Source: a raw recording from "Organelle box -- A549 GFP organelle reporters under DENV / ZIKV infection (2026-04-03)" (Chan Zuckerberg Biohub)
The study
Live A549 human lung adenocarcinoma cells, each well carrying one GFP-tagged organelle marker, were imaged in 3D every 6 hours on a spinning-disk confocal under four conditions: two uninfected replicate wells, Dengue virus infection and Zika virus infection. The collection allows organelle reporters to be compared with and without virus.

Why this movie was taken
It is one of 18 uninfected control fields for this marker, from well B1; fields of one well may overlap and are not independent replicates. Left panel: GFP-tagged LAMP1, a marker for lysosomes, as a maximum projection that may not span the cells' whole depth, shown with gamma 0.7 and fixed contrast; the brightest parts can saturate. Right panel: label-free phase of the same field, one plane, reconstructed from brightfield. Both are grey. Scale 0.352 µm per pixel. There are only 4 frames, at 0, 6, 12 and 18 h after the first frame, so cells can move, divide or detach unseen between frames. No virus was added here. There is no correction for bleaching, drift or focus. The field was not chosen for what it shows and may be uneventful.

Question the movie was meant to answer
In uninfected cells, do the LAMP1 signal, its distribution and the cells' shape or number change over 18 h, and if so how?

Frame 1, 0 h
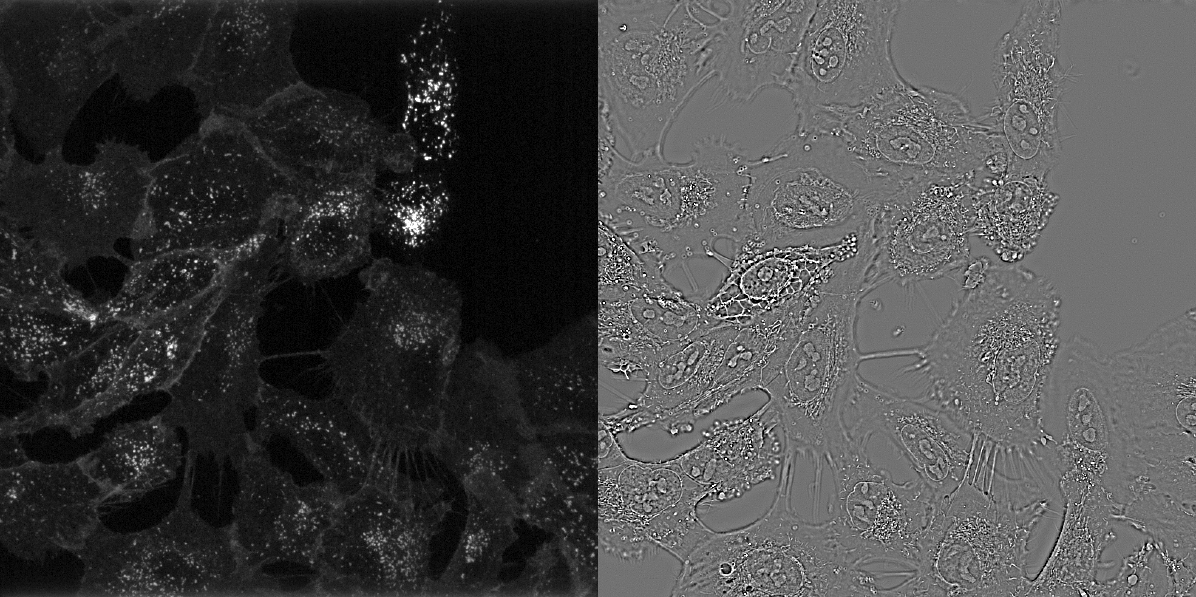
These A549 cells sort GFP-tagged LAMP1, a heavily glycosylated membrane protein, into late endosomes and lysosomes, the acidic compartments that digest endocytosed and autophagic cargo. Microtubule motors position these organelles: in other cells, dynein gathers them near the nucleus, while kinesins carry them outward, a balance that shifts with nutrients and stress. With no virus added, the time course asks how much lysosomes and cells vary on their own over 18 h, the baseline for Dengue and Zika.

At the start, the cells form a loose, spread sheet bordering open substrate. Their intact nuclei with prominent nucleoli indicate interphase, and no obvious mitotic figure is visible. Thin fibres span some gaps, probably retraction fibres or remaining adhesions. One central cell has a narrow, high-contrast, vesiculated body and may be contracting or stressed.

Most cells hold many separate LAMP1 puncta, often concentrated beside the nucleus. Faint signal also outlines cell edges and fibres, consistent with some LAMP1 at the plasma membrane, through which part of the pool is known to pass. Two cells bordering the open area have far brighter puncta but little surface haze; one packs them into a dense cluster, the other spreads them. They may differ in reporter expression or lysosomal load, or contain autofluorescent material.

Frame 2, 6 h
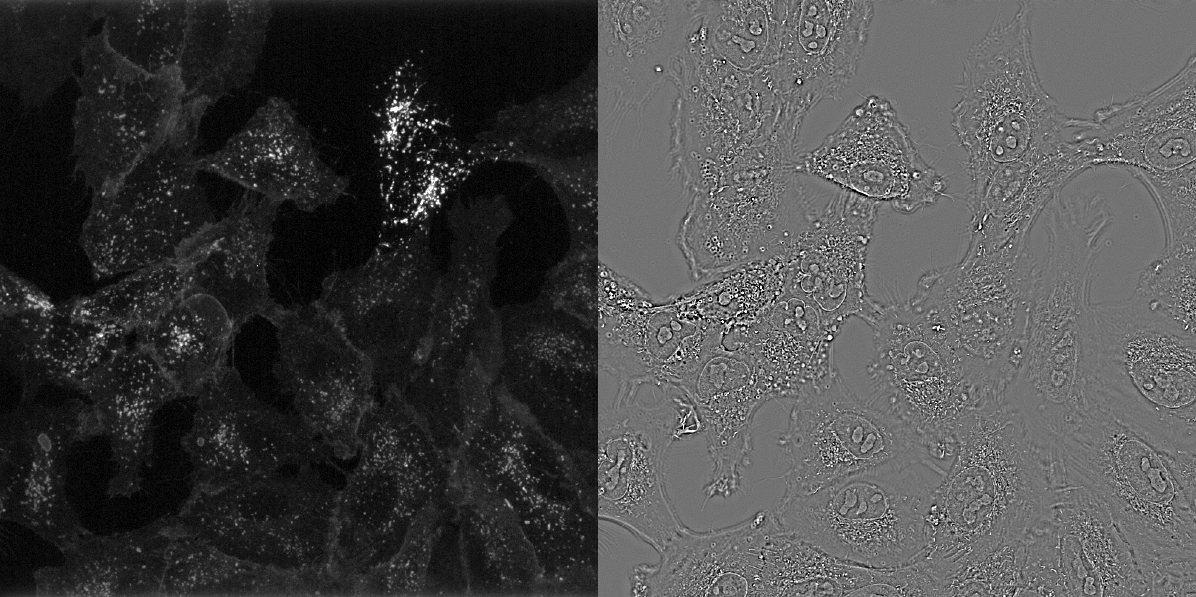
The cells have migrated and respread over these 6 h, as loosely attached epithelial cells tend to do. Cells now occupy much of the formerly open area beside the sheet, new gaps have opened elsewhere, and one triangular cell sits nearly detached from its neighbours. Changed cell shapes and contacts show that drift alone cannot explain this, though individual paths are uncertain. The concave arcs around a gap suggest edges under actomyosin tension between adhesions.

The very bright LAMP1 population persists, probably in the same two cells, now flatter and touching, with two nuclei close together. Their puncta have spread from the dense cluster into radial rows and short streaks, fitting lysosomes distributed along microtubules as the cells spread. The streaks could be tubular lysosomes or organelles moving during acquisition. Elsewhere, LAMP1 puncta remain mostly perinuclear, with no clear general rise or loss. No mitotic or obviously dying cell is visible, and a vesiculated, high-contrast cell, perhaps the one noted earlier, remains attached.

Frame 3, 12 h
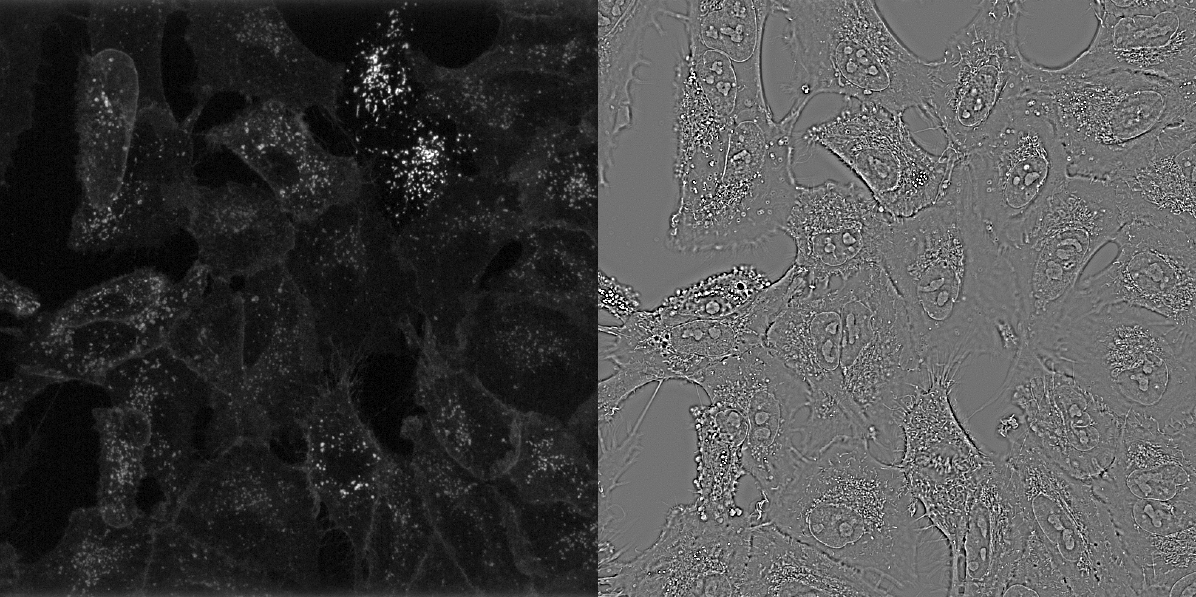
One A549 cell is now dividing, probably in metaphase. Beside the central gap, its chromosomes line up in a band about 19 µm long, without nuclear outline or nucleoli and with clear spindle zones on both sides. LAMP1 puncta are excluded from this region and surround it as relatively large, round bodies; in other cells, lysosomes disperse and enlarge during mitosis (PMC8414588, PMC8909281). The cell has partly retracted, leaving fine fibres at one end, but remains attached.

Around it the sheet closes: open substrate has roughly halved since 6 h, to about 10% of the field. Cells fill the space beside the bright pair, and the triangular cell has regained contact with neighbours. Substrate on the opposite side stays exposed.

The two very bright LAMP1 populations have separated, each around its own nucleus. Their lysosomes have drawn back from radial rows into compact, mostly round puncta, so the earlier spreading was reversible, probably through dynein-driven inward transport or the change in cell shape.

Elsewhere LAMP1 puncta average about 20% dimmer than at 0 h, while the diffuse haze has barely changed. Two close nuclei flanking a straight LAMP1-lined border could be recent daughters, or simple neighbours.

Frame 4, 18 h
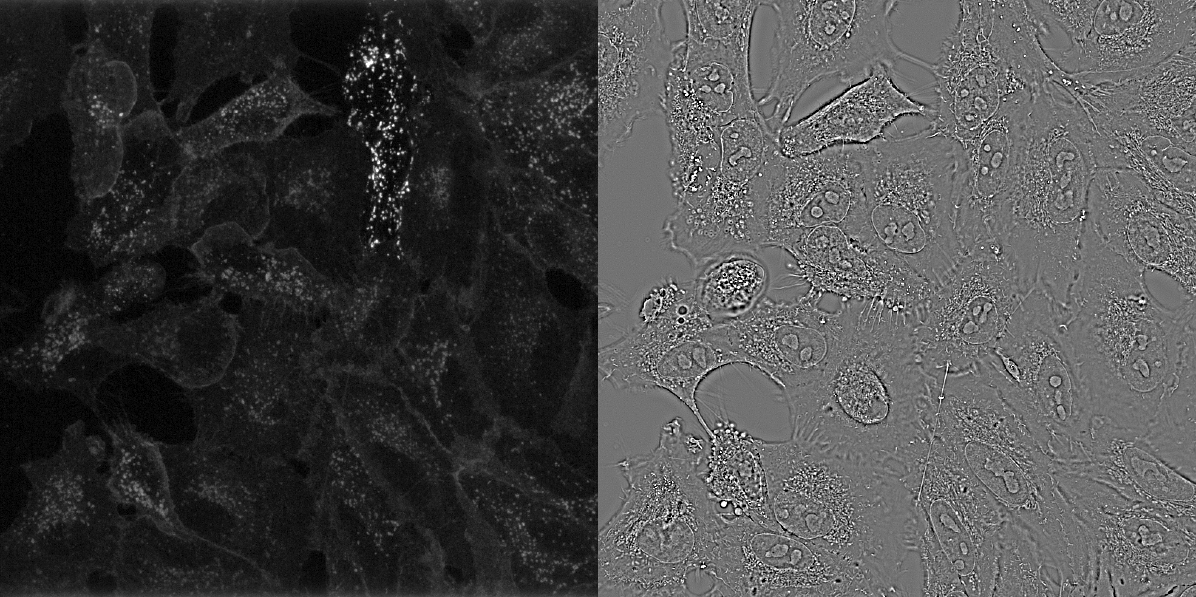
The division seen at 12 h has probably reached late cytokinesis. Where the mitotic cell lay, a straight thread about 52 µm long now runs between two cells with reformed nuclei and nucleoli, carries a bead resembling a midbody, and shows faint LAMP1 along part of its length. It is probably the intercellular bridge of daughters that have crawled apart, although parentage was not followed; in HeLa cells bridges last hours before the membrane is cut (PMC10908825).

Crawling and contraction continue. The gap near the sheet's centre has closed, leaving about 7% of the field open; one angular cell has narrowed and another keeps a long, thin tail.

The two very bright LAMP1 cells are together again, squeezed between neighbours. Their lysosomes have redistributed from compact clusters into an elongated band, with puncta along the cells' flanks. Cell shape and microtubule layout probably steer this, with no virus needed.

At the sheet edge, a vesiculated cell has rounded up while retaining LAMP1 puncta, beside another containing large vacuole-like bodies. With no condensed chromosomes evident, stress or early death seems likelier than mitosis, but is unproven.

Other cells keep discrete, often perinuclear puncta, now on average over a quarter dimmer than at 0 h, with haze unchanged. Bleaching, focus and biology cannot be separated.

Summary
A549 cells digest endocytosed and autophagic cargo in LAMP1-bearing late endosomes and lysosomes, which motors are known to move along microtubules as cells change shape. At 0 h the cells form a loose, spread sheet with scattered, often perinuclear LAMP1 puncta, plus faint signal at edges and fibres that is consistent with surface LAMP1. By 6 h cells occupy much of the open area beside the sheet while the opposite side opens, so total open substrate stays near 21%. It then falls to about 10% at 12 h and 7% at 18 h, when the central gap has closed.

One cell is in apparent metaphase at 12 h, with LAMP1 puncta excluded from its chromosomes and spindle. At 18 h a beaded thread, probably an intercellular bridge with its midbody, spans the same place between two interphase cells.

Two exceptionally LAMP1-bright cells, probably the same pair throughout, show the clearest lysosome repositioning: one scattered and one clustered at 0 h, radial rows at 6 h, separate compact groups at 12 h, an elongated band at 18 h. Changing cell shape and motor balance probably drive this. At the sheet edge, a vesiculated cell is rounded at 18 h, perhaps from stress.

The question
The movie answers this partly. Most cells keep discrete, often perinuclear puncta throughout, but outside the bright pair the brightest puncta lose about 10% of their contrast by 6 h, 22% by 12 h and 28% by 18 h, while the diffuse haze stays within about 5%. Three other uninfected fields lose about 30%, and one Dengue and one Zika field also fall, so the decline is not specific to this field or to infection. Steady haze argues against uniform bleaching alone; slight blurring, selective bleaching or less LAMP1 per lysosome could contribute. Distribution changes within individual cells, most clearly in the bright pair and the mitotic cell. Cell shapes and contacts change in every interval. Visible nuclei rise from roughly 25 at 0 h to just over 30 at 12 and 18 h. At least one cell was dividing, so proliferation occurs, but cells cross the field border and its share of the increase is unknown. One field cannot represent the well or the uninfected population.

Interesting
The two bright cells keep intense puncta at every time point yet show little surface haze. Three similar cells occur in a field of the other uninfected well, so this is a recurring type. It could mean different reporter expression, greater lysosomal load, autofluorescent material in cells with little reporter, or less LAMP1 at the surface. Imaging reporter-free cells, LAMP1 antibody staining with and without permeabilization, and an acidity dye would separate these.

LAMP1 traces smooth oval contours in a few cells, notably near the sheet's upper edge region at 12 and 18 h. The 12 h contour is about 56 µm long, over twice the nucleus's length, and encloses organelles, so it is probably the surface membrane of a narrow cell overlapping its neighbour. At 18 h part of a contour follows a nuclear edge, leaving some doubt. The original z-stacks with membrane and nuclear-envelope markers would decide.

Vesiculated, high-contrast cells recur from 0 h, and one is rounded beside a vacuole-bearing cell at 18 h. This might be a persistent stressed state that sometimes leads to death, but identity across frames is uncertain and confidence low. Imaging every few minutes with caspase and membrane-permeability dyes would test it.

